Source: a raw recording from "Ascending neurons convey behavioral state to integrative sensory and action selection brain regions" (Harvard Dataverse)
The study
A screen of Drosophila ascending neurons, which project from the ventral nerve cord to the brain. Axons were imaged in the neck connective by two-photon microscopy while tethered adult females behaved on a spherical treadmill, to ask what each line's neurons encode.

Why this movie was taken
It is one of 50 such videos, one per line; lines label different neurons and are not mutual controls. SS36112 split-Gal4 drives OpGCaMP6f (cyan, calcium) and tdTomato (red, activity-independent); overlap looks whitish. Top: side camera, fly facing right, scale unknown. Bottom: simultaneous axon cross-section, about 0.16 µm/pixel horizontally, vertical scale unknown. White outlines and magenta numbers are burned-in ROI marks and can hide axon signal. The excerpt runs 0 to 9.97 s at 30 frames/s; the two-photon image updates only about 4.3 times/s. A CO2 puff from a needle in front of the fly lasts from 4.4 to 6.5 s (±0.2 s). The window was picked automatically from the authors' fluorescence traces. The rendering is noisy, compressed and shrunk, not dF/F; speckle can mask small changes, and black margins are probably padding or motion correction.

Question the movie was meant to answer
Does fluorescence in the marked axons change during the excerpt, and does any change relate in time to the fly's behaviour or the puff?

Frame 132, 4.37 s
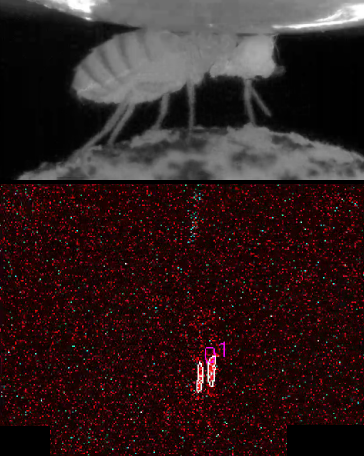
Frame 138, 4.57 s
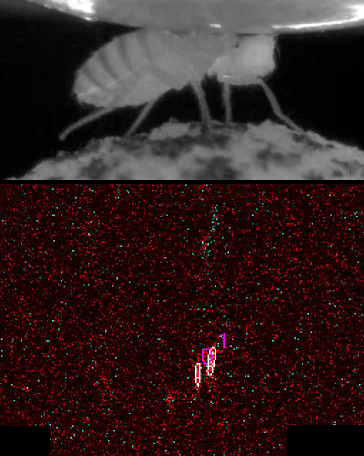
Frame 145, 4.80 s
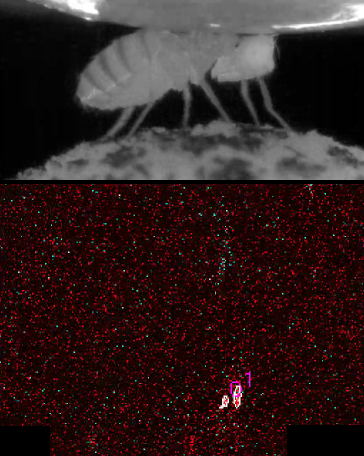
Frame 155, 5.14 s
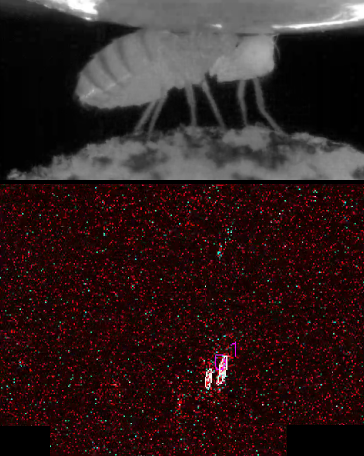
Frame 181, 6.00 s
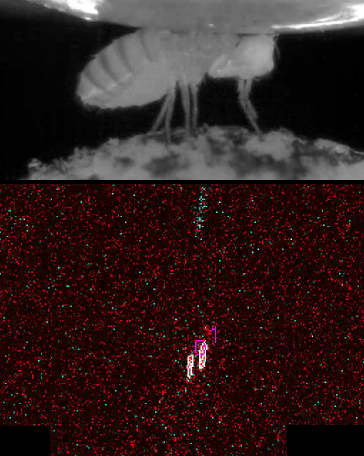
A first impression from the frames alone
Axonal calcium is highest while backing is weakest, and lags the fastest retreat. Seen: the ball reverses at about 4.45 s and moves headward fastest in the first surges, yet the 4.57 s axon image is dim and the 4.80 s image is ambiguous. The axons are bright from 5.03 to 5.97 s, when the fly only creeps or stands. Established knowledge: GCaMP6f rises within roughly tens to hundreds of milliseconds, so indicator delay could explain part of the half-second lag, but less easily a high signal lasting through near-standing. Inference: the neurons may integrate backward steps, report a sustained state, or receive a delayed sensory drive. A simple readout of backward speed fits less well.

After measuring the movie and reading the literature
Puff-sensing axons stay bright while fly stands
In one puff event, a walking fly jerked backward at once and then almost stopped, while two marked nerve fibres to the brain were clearly bright only a fraction of a second later and stayed bright through most of the pause, which fits the source paper's conclusion that they report the puff and not the retreat.

First, what could not be shown: with one puff in one fly, this movie cannot tell whether the axons follow the puff or the retreat. The one available test went slightly against the puff: backward speed, blurred by a freely chosen indicator kernel, fits with R2 0.81, against 0.69-0.75 for the puff. The preference for a puff signal comes from the source paper.

What is seen is clear. The fly walks forward until gas arrives from the front. At about 4.45 s the ball reverses, peaking near 780 px/s, and half of all headward travel is finished by 4.6 s. At 5.5-6.2 s the fly is nearly standing, at 7 px/s on average.

The two outlined axons are ordinary at 4.57 s and uncertain at 4.80 s, when tissue shifts and one outline collapses. Pooled, 5 of 5 scans from 5.03 to 5.97 s exceed all 36 baseline scans, and the same holds for each axon alone, narrowly on the right. By 6.20 s the signal is near baseline, with a partial rebound at 6.43 s.

Could rendering or excerpting have produced this? The panel is compressed, outlined and partly saturated in red, and the window was picked from the fluorescence traces, so seeing a response is no surprise and the shuffle p value is optimistic. The rise survives three mask sizes and unsaturated red around the axons does not rise, but mean cyan just outside the outlines does not rise either, so the late plateau rests on interior pixels. Sampling at 0.23 s with unknown display delay can by itself stretch or create much of the half-second lag.

The first reader's observation therefore holds, and its interpretation only partly. Delayed sensory drive is compatible. The claim that a speed readout fits less well is not supported on these pixels, although that readout misses the sharp fall at 6.20 s.

The source paper names SS36112 as puff-responsive, notes that puffs often cause brief backward walking, reports that these neurons do not encode it, and finds that air works as well as CO2. It speculates that leg touch is the input. Brightness while standing in the puff is what this predicts. The late start and early fall are not discussed in the passages I read, and neither is established here.

No other SS36112 movie was available; four other lines label other cells. The event is real, ordinary and already explained. Aligning the deposited SS36112 air and CO2 trials to puff onset and offset, with and without retreat, would settle what remains.

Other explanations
1. Backward speed filtered by the indicator. For: best single regressor tested, R2 0.81 with rise 0.3 s, decay 0.7 s, so the first reader's 'fits less well' is not borne out. Against: predicts 116 then 106 at 5.97 and 6.20 s where 138 then 81 are seen; 1 event, free kernel; the paper excludes backward-walking encoding in this line. Probability about 0.08.

2. Integrated backward steps or sustained retreat state. For: a sign-only backing regressor gives R2 0.79. Against: rises and falls nearly with the puff; the paper's conclusion. Integrated distance itself was not fitted. Probability about 0.05.

3. Standing still. For: overlaps the bright scans. Against: R2 0.50; the one slow scan outside the puff epoch (2.47 s) is at baseline (67), and 6.20 s is dim while still (81). Probability about 0.03.

4. Motion, outline or display artefact. For: outline paint lies in the mask, red is partly saturated, the surrounding ring shows no cyan rise. Against: both axons, 5 of 5 scans, three mask sizes, normal position at 5.27-5.97 s. Probability about 0.04.

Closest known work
PMC10076225 (opened; nearest, the source paper): same line, stimulus and conclusion. It pools many epochs; what is left is only the shape of this one response (late start, early fall), which is not established here.
PMC6197219 (opened): neck-connective imaging of moonwalker descending neurons, active before backward ball rotations, and dorsal moonwalker ascending neurons, active during limb push-down. Same method, different cells; activity there is tied to movement.
PMC12048489 (opened): ascending leg chordotonal (club) axons and 8B/10B interneurons target AVLP and other regions carrying wind and mechanosensory signals. Connectivity only; no link to SS36112 in the passages read.
PMC7793622 (search result only, not opened): airflow tuning of central-complex P-FN neurons.

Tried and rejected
First mask: outlines fill the axons, almost no interior pixels; replaced by eroded hulls and varied.
Kernel fits for puff, backward speed, backing sign and stillness: cannot separate regressors with one event. A planned fit without the 4.80 and 6.20 s scans was mislabelled in a check (nothing was dropped) and is not used.
Ring around the outlines as an outline-free signal: no rise in mean cyan; counts against the late plateau.
Top cyan streak: does not follow the rise, but at 4.80 s it is -2.4 SD, consistent with tissue displacement.
Other lines: noisy, sometimes fewer than 30 pixels. R36G04 showed no clear rise at its 8.0-8.5 s puff, and SS36131 a higher reading during part of an unprompted backing bout with changing mask size; not pursued.
Literature searches found nothing closer; the kinetics search supplied no number.

